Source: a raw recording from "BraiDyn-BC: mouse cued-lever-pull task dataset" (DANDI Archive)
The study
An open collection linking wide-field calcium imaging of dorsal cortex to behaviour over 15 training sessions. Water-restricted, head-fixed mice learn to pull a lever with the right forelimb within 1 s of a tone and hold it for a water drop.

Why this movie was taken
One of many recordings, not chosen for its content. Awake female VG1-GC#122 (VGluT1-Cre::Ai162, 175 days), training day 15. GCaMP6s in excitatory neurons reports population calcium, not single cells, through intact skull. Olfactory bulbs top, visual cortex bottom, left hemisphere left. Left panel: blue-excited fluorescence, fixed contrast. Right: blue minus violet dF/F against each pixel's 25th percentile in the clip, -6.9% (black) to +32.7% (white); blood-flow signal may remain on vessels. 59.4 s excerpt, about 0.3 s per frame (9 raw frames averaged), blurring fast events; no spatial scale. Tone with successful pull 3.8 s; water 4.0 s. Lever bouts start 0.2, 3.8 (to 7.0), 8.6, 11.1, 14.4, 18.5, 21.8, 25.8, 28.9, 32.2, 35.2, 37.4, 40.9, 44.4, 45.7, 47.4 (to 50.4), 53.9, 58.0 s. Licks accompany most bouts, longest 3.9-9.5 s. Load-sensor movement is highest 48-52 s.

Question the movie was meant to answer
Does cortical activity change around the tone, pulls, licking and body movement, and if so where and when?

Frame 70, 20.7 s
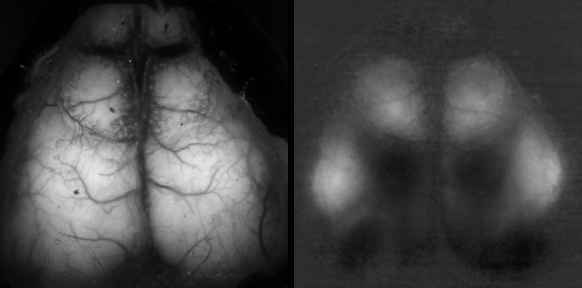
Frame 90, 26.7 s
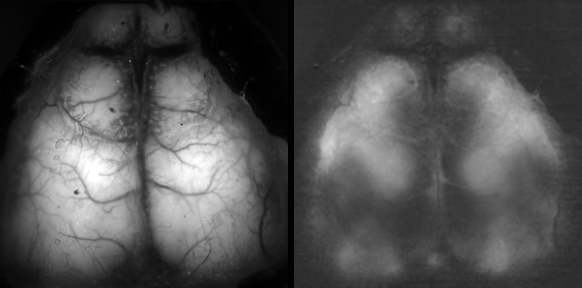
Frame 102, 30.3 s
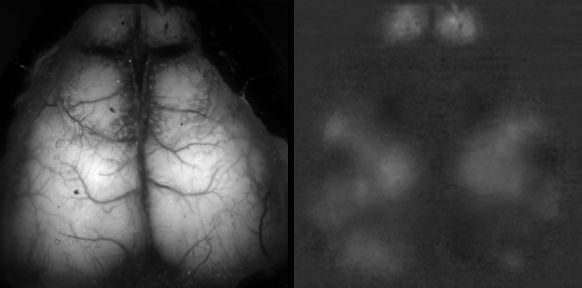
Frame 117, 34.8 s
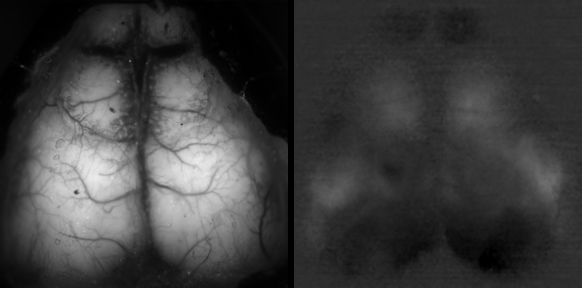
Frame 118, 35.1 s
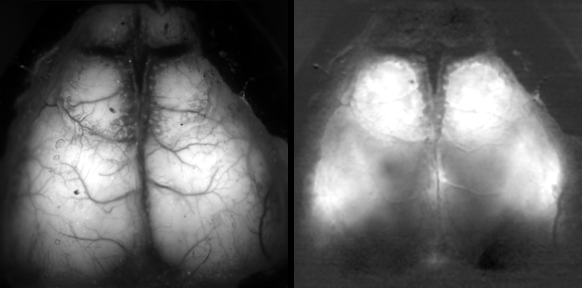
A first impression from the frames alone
Near-synchronous bilateral frontal plus lateral somatosensory bursts that leave limb cortex behind. Frames: at 20.7, 35.1 and 37.5 s both territories go from low or faint to strongly raised within one 0.3 s frame. The signal has a sharp posterior frontal border, limb cortex lags and visual cortex stays low. Frontal signal has already lost much of its height one frame after the 35.1 and 37.5 s peaks, and raw fluorescence changes too. The 35.1 s burst saturates the display, and the last two are about 2.4 s apart. Knowledge: frontal and barrel whisker areas are strongly connected across and within hemispheres, and some GCaMP6 lines show large, brief, bilateral epileptiform events (PMC5604087). Inference: this is either a whisk or face-movement loop, a rebound from a quiet state, or an interictal-like event. The brevity, size and preceding trough do not separate these.

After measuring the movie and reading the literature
Seizure-like brain flashes in one training mouse
One of four mice examined repeatedly showed sudden, very large, half-second flashes of activity on both sides of its cortex, resembling the between-seizure spikes known from some calcium-sensor mice; no electrical recording was available to prove it.

What is missing comes first. There was no LFP, no face video, no 30 Hz trace and no violet-only channel, so an epileptiform cause is inferred, not shown.

The bursts themselves are real in 3 of 3 reported cases. At 20.7-21.0, 35.1 and 37.5 s both frontal cortices and both lateral somatosensory territories jump to about 14-32% dF/F within one or two 0.3 s frames, then fall to baseline in about three. Raw blue fluorescence rises equally, background and olfactory bulbs stay flat, and image shift is at most 0.15 px. Limb cortex is weaker, not measurably later.

The strongest evidence is in the other movies. Two earlier sessions of the same mouse hold 11 and 9 such events per minute. Across its three sessions, 22 events form a cluster at 17-35% prominence; a 23rd is cut off by the clip end. Three other mice of this genotype, one minute each, have none. The separation survives dividing by each movie's IQR: 3.2-7.0 against maxima of 2.5, 0.7 and 1.1. So this concerns 1 of 4 mice. The frontal-plus-lateral pattern is not fixed: on days 8 and 9 limb and visual cortex often join.

I favour interictal-like discharges (0.65), because size, brevity, symmetry and anterolateral emphasis match Steinmetz et al. 2017. The main rival is an exaggerated normal twitch or pull onset (0.28), and real evidence supports it. Sixteen of 23 events start within 0.45 s of a lever onset (6.6 expected, p = 0.0003) and 12 of 23 near a lick onset (p = 0.009). The windows were chosen afterwards, at 0.9 s the lever link is p = 0.06, and only day 9 is clear alone. The first rise precedes the lever in 8 of 16 matched events, shares its bin in 7 and follows in 1, which fits either direction. Against the rival, 40 of 57 lever bouts lack a burst, 5 of 23 bursts have no lever or lick onset nearby, and load is not raised, although a 2-s average could hide a twitch.

Averaging nine frames can widen but not create these events. One-minute excerpts make rates and day-to-day change uncertain.

The dataset paper says its animals showed no aberrant short, large activity, citing Fig. S2, which I could not open. For this animal the clips appear at odds with that. Steinmetz lists Slc17a7-Cre with Ai93 at 1/5 and no Ai162 in the table I read; I found no other report, but the Ai162 line paper was unavailable. What remains new is one further genotype and the lever timing. Screening this mouse at 30 Hz with whisker video, including rest, is the next test.

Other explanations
1. Exaggerated but physiological whisk, face or pull-onset twitch (about 0.28). For: frontal plus lateral pattern, lever and lick coupling, and activity starting before the lever in 8 of 16. Against: separate cluster, absent in 3 of 3 other mice making similar spontaneous pulls, absent at 40 of 57 bouts in this mouse, load not raised, 5 of 23 without a lever or lick onset, and near whole-cortex recruitment in 2 day-8 events (98-100% of cortex pixels rise >10%). A low 2-s load average could hide a brief twitch, so this rival is not excluded.
2. Rebound from a quiet state (about 0.05). For: some events follow troughs and load is low. Against: the pre-event level ranges over the 7th-88th percentile.
3. Imaging artefact (about 0.02). Against: raw blue rises alike, background and bulb stay flat, shifts are at most 0.15 px, patterns are anatomically bounded. For: shifts at several events reach the 95th percentile, and violet alone was not seen.
4. Spike-wave or tonic-clonic seizure: not supported, since these are single sub-second events. Faster structure within a bin is untested.

Projection, averaging, excerpting: a dorsal wide-field view mixes depths, so source layer is unknown. Nine-frame averaging can blunt and widen events but not create them; after further 0.6 s binning 18 of 23 still exceed 15%. The 25th-percentile baseline sets scale, not shape. One-minute excerpts make the rates, and the apparent fall from day 8-9 to day 15, unreliable.

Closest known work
PMC5604087 (Steinmetz 2017; opened): nearest. Same: brief, large, nearly always bilaterally symmetric events, strongest in anterolateral somatosensory/motor/frontal cortex, variable visual spread, a prominence-width cluster. Differs: mainly Emx1-Cre;Ai93, rare Slc17a7-Cre;Camk2a-tTA;Ai93 (1/5) and Emx1;Ai94 (1/4); no Ai162 in the Table 2 I read; LFP available; no obvious behavioural manifestation. Left as new: one VGluT1-Cre;Ai162 mouse with look-alike events, partly timed to lever onsets.
PMC12307678 (source; opened): states such activity absent.
PMC13326863 (opened): brief whisking with whole-body twitches; supports the movement rival, but recorded auditory cortex.
PMC9671502 (opened): self-initiated lever pulls in Ai93/Ai94 mice; my keyword search returned no epileptiform mention.
PMC5550430 and PMC10998915 (search abstracts only): drug-induced V1 interictal events; seizures from viral GCaMP6s in dentate gyrus.
PMC6086366 (Ai162 line paper, id from memory): not available, so an earlier Ai162 report cannot be ruled out.

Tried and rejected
- Motion, clipping, subtraction and background artefacts: rejected.
- Limb lag: none at 0.3 s.
- Preceding trough as a rule: rejected.
- Fixed frontal-plus-whisker pattern: holds on day 15, not days 8-9.
- Bout duration with and without bursts: no consistent difference (medians 0.1/0.4, 0.4/0.3, 0.45/0.6 s).
- Discharge jerks the lever, or pull triggers discharge: order is ambiguous.
- Lever coupling with a 0.9 s window: p = 0.06.
- Hemispheric lag: not testable at 0.3 s.
- Not counted as clear events: day 8 frame 141 (12% prominence) and frames 129-130, day 9 frame 175 (fast or large, but weaker or mainly posterior).
- Correction of my first draft: '42 of 57 bouts without burst' used a rise threshold that missed the day 9 51.0 s event; the onset-matched count is 40 of 57.
- Searches for Ai162 with epileptiform activity found none.

